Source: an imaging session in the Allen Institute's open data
# A small eye movement makes an old picture new to visual cortex, but the mouse is rarely fooled

Neurons in primary visual cortex (V1) respond less to a picture each time it is repeated, and recover when a different one appears. That recovery looks like a ready-made signal that the world has changed. In the mouse described here, it had a second cause. When the eye jumped a few degrees between flashes, the cells answered the unchanged picture almost as strongly as they answered a new one. When the eye came back within three seconds, they were still largely adapted. The pathway from eye to cortex seems to keep a short memory of what fell on each part of the retina.

The mouse treated the two surges differently. It ran nearly all the time and met about half of the real changes by braking hard, long before it licked. After a surge that followed its own eye movement, it usually ran on.

## The circuit and the task

Excitatory cells in layer 2/3 of V1 receive input from layer 4 and from one another, and pass the result to higher visual areas. Each responds to particular patterns in a small region of the visual field. Here 294 of them were imaged 175 µm deep, in a field of about 350 by 400 µm, in a four-month-old male mouse. They expressed GCaMP6f, a protein that brightens with the calcium that enters during spikes.

The head-fixed mouse watched one of eight natural pictures flash for 250 ms every 750 ms. Licking within about three quarters of a second of a change of picture earned water. About one flash in twenty was skipped. The task lasted an hour, with grey screen on either side and a film at the end. The mouse had been trained on other pictures, and this was its second session with these.

"Response" below means the brightening of cell bodies after removing light from the neuropil, the surrounding mesh of axons and dendrites. An "ordinary repeat" is a fifth or later flash with the eye still, matched for picture and time in the session. All measurements come from this one session. Other studies are named where they are used.

## A few scattered cells carry each picture

The code was sparse. Most cells showed some trace of a response, but only 74 (25%) brightened reliably by more than 2% to any picture, and 56 of these did so to just one. Twenty-five cells supplied half of the activity detected during flashes. Even so, the population identified the picture on 94% of held-out flashes, where chance is 12.5%. Many quiet cells simply lacked the right stimulus: 95 of the other 220 responded reliably to the film.

Preferences formed no map. Cells 15 to 50 µm apart shared a favourite picture 14% of the time, and cells more than 200 µm apart 15% of the time. Flash-to-flash fluctuations were barely shared, with correlations of 0.018 for near pairs and 0.011 for far ones. Distant cells with the same favourite were as correlated (0.019) as neighbours, which suggests that common input matters as much as position.

A new picture evoked 1.8 times the response to an ordinary repeat. Only four cells were clearly excited by a skipped flash. The population therefore responded to pictures it had not seen lately, and hardly at all to a broken rhythm.

## The legs answer before the tongue

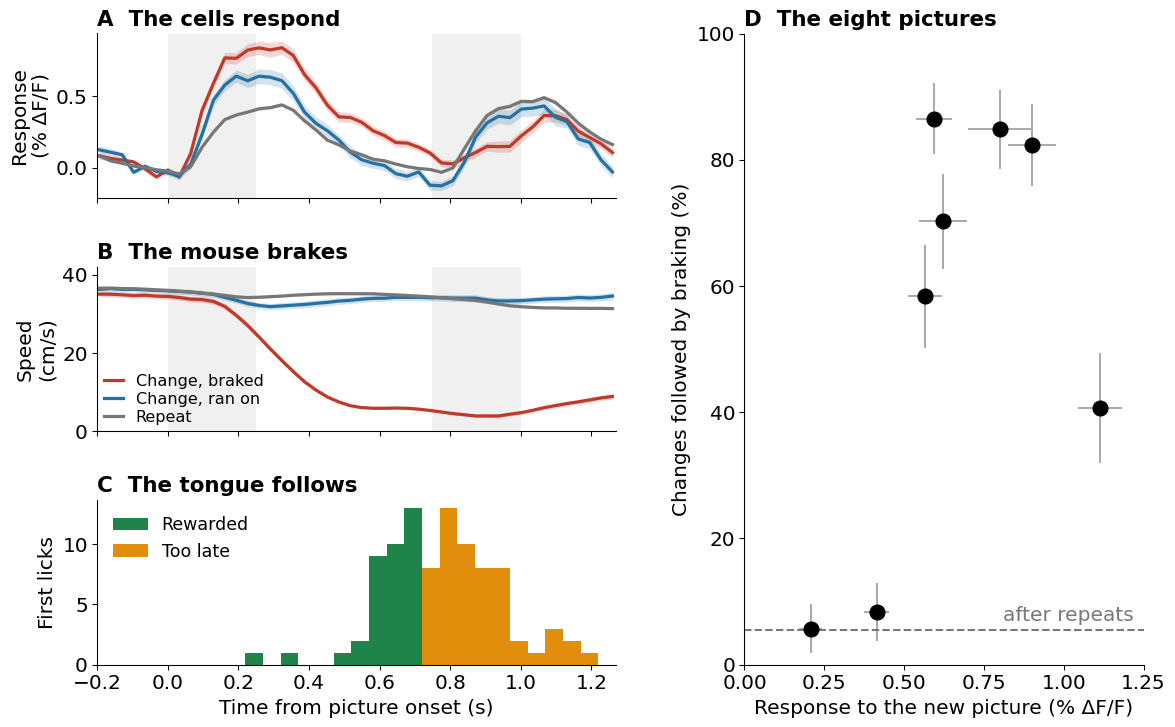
*A–C: mean response of all cells, running speed and first licks after a change. Grey bands mark flashes; ΔF/F is fractional brightening. D: each point is one picture. Error bars and shading in the figures show standard errors.*

By its rewards, this mouse was poor at the task. It earned water on 38 of 303 changes (13%). Its running shows that it noticed far more. It was moving 90% of the time, at a median of 31 cm/s. Of 280 changes that arrived while it ran, 153 (55%) made it brake, meaning that speed fell by more than half before the next flash. Only 5% of repeats did. Braking was close to all-or-none, taking the mouse from 35 to 7 cm/s on average.

The cells distinguished a change from a repeat about 65 ms after the picture appeared. By 100 to 130 ms the brain had begun to shift slightly under the microscope, presumably as the body braced. The wheel slowed from about 170 ms. The first lick came at a median of 780 ms, just past the deadline, so 56 of the 93 licks that answered a change went unpaid. If V1 triggers the brake, it must do so with roughly its first 50 to 100 ms of firing.

Braking and licking behaved like two stages. Of 90 licks that answered a change during running, 88 came with a brake, but 65 brakes ended without a lick. Within a minute of a reward, 84% of brakes led to a lick, compared with 42% at other times. Braking itself hardly differed (58% and 53%). A plausible reading is that a fast visual pathway stops the animal, and motivation then decides whether it licks.

## The cells register changes that the mouse ignores

Braking depended heavily on which picture arrived. Two pictures stopped the mouse on only 6% and 8% of changes, while the other six did so on 41% to 86%. The order of a pair mattered. Changes from one of the two weak pictures to one of the six strong ones produced braking in 53 of 64 cases. Changes in the opposite direction produced it in 2 of 60.

A circuit that measured the difference between two pictures would treat both directions alike. A circuit that detects a rise in activity would not. Hu and colleagues (2021, PLoS Computational Biology) found such asymmetry in this task and partly reproduced it with a network whose synapses weaken with use. In keeping with that idea, the two ignored pictures drove these cell bodies least when they arrived.

The match goes no further. The picture that drove the cells most stopped the mouse only 41% of the time, and the correlation across all eight was uncertain (r = 0.53, p = 0.17). For given pictures, a larger response on one trial did not predict braking (r = 0.07). Neither did speed, pupil size or the cells' activity just before the change. On the 127 changes that the mouse ran through, the cells still responded at 1.6 times the ordinary level, and they identified the new picture on 126. The information was in V1 on those trials and did not stop the mouse, perhaps because later circuits read V1 more coarsely, or attend to other parts of the picture.

## Gaze selects which cells respond

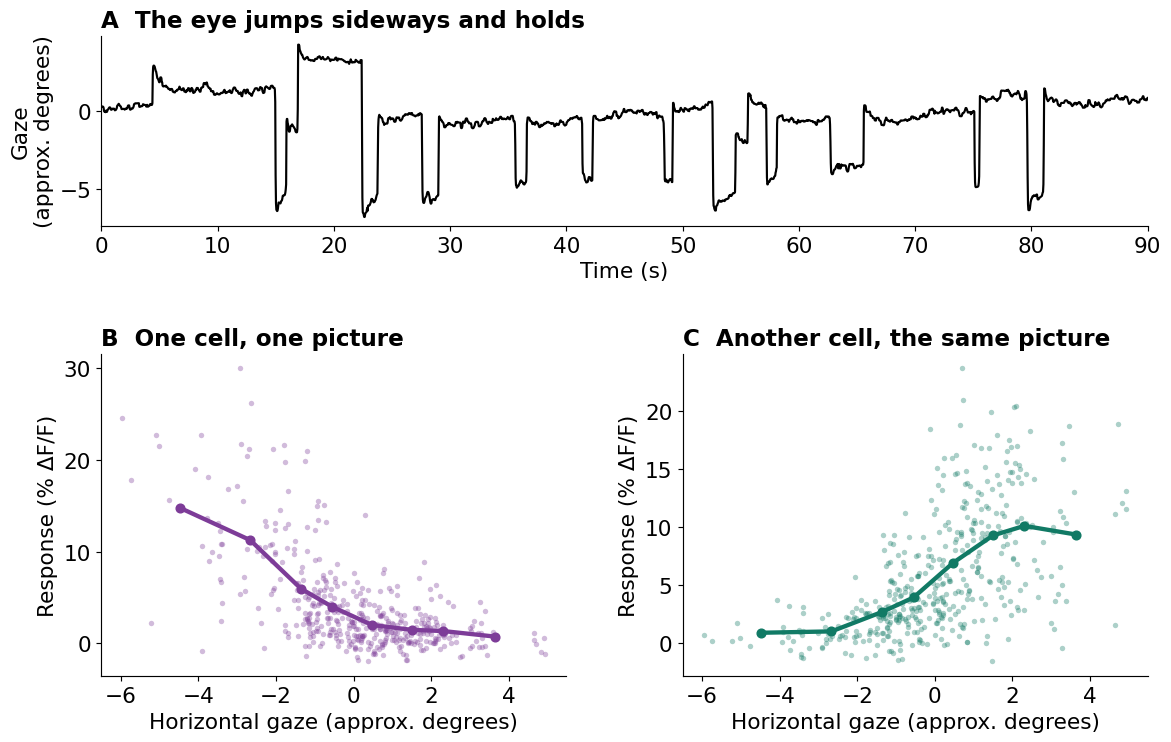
*A: ninety seconds of horizontal eye position. B, C: two of the most gaze-sensitive cells, responding to the same picture. Each dot is one flash. Degrees are approximate.*

The mouse made about ten saccades, or rapid eye movements, per minute. They were mostly horizontal and, by an uncalibrated estimate, typically about 4° in size. Between them the eye held still, so the same picture landed on slightly different parts of the retina at different times.

These small offsets switched cells on and off. Of the 74 strongly responsive cells, 39 responded at least twice as strongly with the gaze to one side as to the other, for positions roughly 4.5° apart. Each did so in both of two separate sets of trials. With the eye record shifted in time, about two cells passed the same test. Some cells favoured one side and some the other, even for the same picture, so a general change in excitability cannot be the cause.

Gaze accounted for 8% of a cell's flash-to-flash variance on average, and 54% in the strongest case. Running speed, pupil size and brain motion each accounted for less than 1%, although this mouse offered little true rest for comparison.

The likely mechanism is optical. A cell that needs an edge at a particular place loses that edge when the eye moves, while another cell gains one. A signal about eye position could also contribute. Either way, some of what looks like unreliable firing in a head-fixed mouse is an orderly consequence of where the eye is pointing.

## A saccade renews the response to a repeated picture

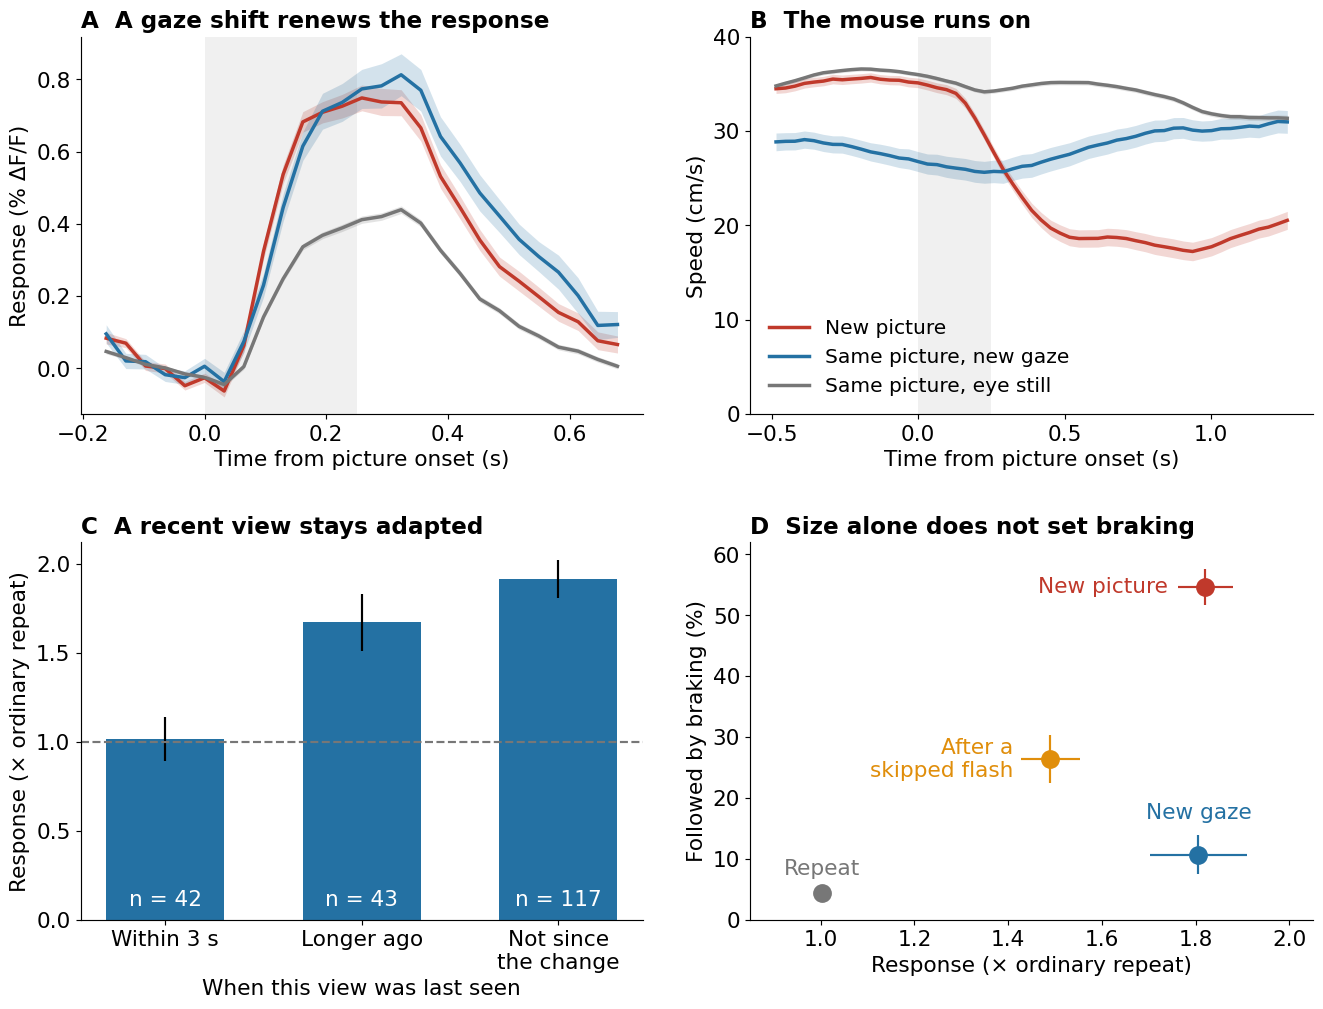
*A, B: responses and running after a real change, after a saccade to a fresh view of the same picture, and after an ordinary repeat. C: the response after a saccade, sorted by when the picture was last seen from that gaze position. D: response size against braking.*

If a saccade brings different inputs into play, those inputs should be rested. On 202 occasions the eye jumped during the grey gap before a repeated picture. The next flash evoked 1.68 times the ordinary response (95% interval 1.53 to 1.85), close to the 1.82 for a real change. The neuropil showed the same effect. One flash later, with the eye held in its new position, the response was back down to 1.14.

Saccades tended to come as the mouse slowed or sped up, but body movement did not explain the surge. Flashes with matching speed, pupil size and brain motion, and no saccade, gave 1.03. Nor was it simply a response to moving the eye. Saccades across a blank screen produced only about a third of the extra brightening. The surge was also specific to the picture. The cells that gained after a saccade resembled those that gained when that picture first appeared (r = 0.53), and bore little relation to those that gained for other pictures (r = 0.05).

Return movements were the most telling. When the eye came back to a position from which it had seen the picture within the last three seconds, most of the surge was missing. The response was 1.0 to 1.2 times ordinary, depending on how exact a return is required. After a longer absence it was 1.67, and for a view not seen since the picture changed it was 1.91. Discrete calcium events, which do not carry the fading glow of the previous flash, kept about a fifth of the surge on quick returns. A saccade therefore does not wipe adaptation clean. The old view seems to stay adapted while the eye is elsewhere, and to recover over several seconds.

Direction complicates this result. Saccades one way gave larger surges than saccades the other way (2.07 and 1.29), and most quick returns went the weaker way. Among similar-sized saccades in that weaker direction alone, fresh views still gave about 1.7 and recent views 1.1, but allowing for direction, eye position and running together roughly halves the advantage of a fresh view. Direction mattered even when the picture really changed. A new picture evoked 1.6 times its usual response after 12 saccades in the stronger direction, and 0.8 times after 15 in the weaker. Part of the surge is therefore probably a boost tied to direction, separate from adaptation.

Synapses that weaken with use could explain the rest, since each carries input from one part of the retina and recovers on its own. The recording cannot say whether the adapting stage lies in the retina, the thalamus or the cortex.

## The mouse rarely brakes for the surge it causes

Such a memory poses a problem for an animal that detects change by a rise in activity. Every glance should raise a false alarm. Mostly it did not. On 94 occasions the running mouse made a saccade to a fresh view of the same picture. The cells responded at 1.81 times the ordinary level, the same as for a real change. Yet the mouse braked on only 11% of these flashes, compared with 55% of changes. It licked after 3%, compared with 32% of changes.

Even those few brakes may not have been false alarms. They mostly followed saccades in the stronger direction, which came as the mouse was already slowing (22%, against 2% for the other direction). With speed and acceleration matched, ordinary repeats were followed by braking 10% of the time, and real changes still 57% of the time.

The mouse could be fooled in another way. A skipped flash gave the cells extra time to recover, and the returning picture evoked 1.49 times the ordinary response. After this smaller surge the mouse braked 26% of the time, whereas in the gap itself it did so 5% of the time. The pictures that best stopped the mouse as changes also tended to stop it after a gap (r = 0.73). Summed activity in this patch therefore cannot be the whole trigger.

There are three candidate explanations. The first is that the brain warns itself of its eye movements. Miura and Scanziani (2022, Nature) showed that the pulvinar, a thalamic nucleus, sends mouse V1 a saccade signal that makes self-generated image motion distinguishable from external motion. The second is speed. Over the first 140 ms, when the brake is being triggered, the response after a saccade was only 1.7 times ordinary, against 2.4 for a real change. The third is pattern: after a saccade, the population still identified the picture correctly 97% of the time, so a circuit that checked identity would find nothing new. This session cannot choose among them, although the last two do not explain braking after a gap, when the picture was also unchanged and early calcium events were weaker still.

## Responses dip after the mouse brakes for a change

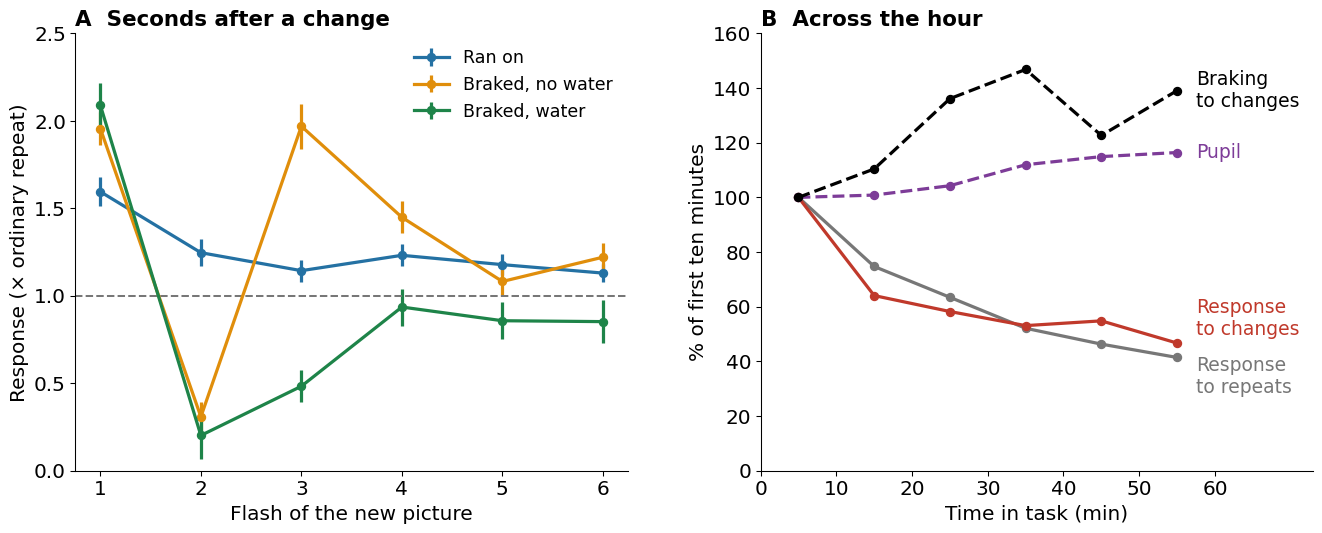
*A: responses to successive flashes of a new picture, sorted by what the mouse did. B: responses, pupil diameter and braking over the hour.*

Adaptation after a change did not follow a smooth curve. When the mouse ran on, the second flash evoked 1.25 times the ordinary response. When it braked, the second flash evoked only 0.28. The fading glow of the first response exaggerates this gap, but discrete calcium events and the neuropil both showed a drop of about half. The eye remained open.

Running is known to amplify visual responses in V1 (for example Pakan and colleagues, 2016, eLife), so stopping should reduce them. Stillness alone seems insufficient, however. Steady standing lowered responses by only a quarter. A few seconds into drinking they were 0.96 of ordinary, although the mouse was still nearly stationary and its brain still displaced. Nor was braking itself enough, since brakes at other times left responses at about 0.9. One guess is that an abrupt stop cued by a new picture recruits a short burst of inhibition, though a brief movement of the tissue out of focus cannot be fully excluded.

What happened next depended on water. After a reward the mouse stayed put, its pupil narrowed by 6%, and it made no immediate saccade in any of 36 trials. After an unrewarded brake it set off again, its pupil widened by 2%, and it made a saccade in 57 of 117 trials. On those unrewarded trials the third flash evoked as much activity as the change itself. This could be mistaken for a signal of missing reward, but it followed the eye. The response was 2.8 times ordinary when gaze had shifted and 1.1 when it had not.

## Responses halve over the hour while detection holds

Between the first and last ten minutes, responses to repeats fell to 41% of their starting size, and responses to changes fell to 47%. The neuropil response fell in step. The mouse showed no sign of drowsiness. It ran as fast as before, its pupil widened by 16%, and it braked for 43% of changes at the start and 60% at the end, a rise too small to be certain.

A failing recording is an unlikely explanation. Resting fluorescence fell only 8%, and the cells kept their relative brightness (r = 0.99), which argues against a large drift in focus. Calcium events kept their size and became rarer. Their rate on the grey screen was the same before and after the task, at 0.7 per cell per minute. The closing film then drove 4.3 events per minute, more than the pictures had at the start (3.9) or the end (1.7).

The cells had probably habituated to these still fairly new pictures. Responses in mouse V1 are known to decline over minutes of repetition (Chaloner and Cooke, 2022, Frontiers in Cellular Neuroscience), and familiar pictures drive these cells less than novel ones in this task (Garrett and colleagues, 2020, eLife). A slow change in arousal cannot be separated from habituation here.

Through the decline, a change remained about twice as effective as a repeat (1.9 times at first and 2.1 at the end). A late change evoked about as much activity as an early repeat, yet the mouse usually braked for the former and ignored the latter. If later circuits use the summed activity of these cells to detect change, they must judge it against its recent level, and they must somehow allow for movements of the eye.

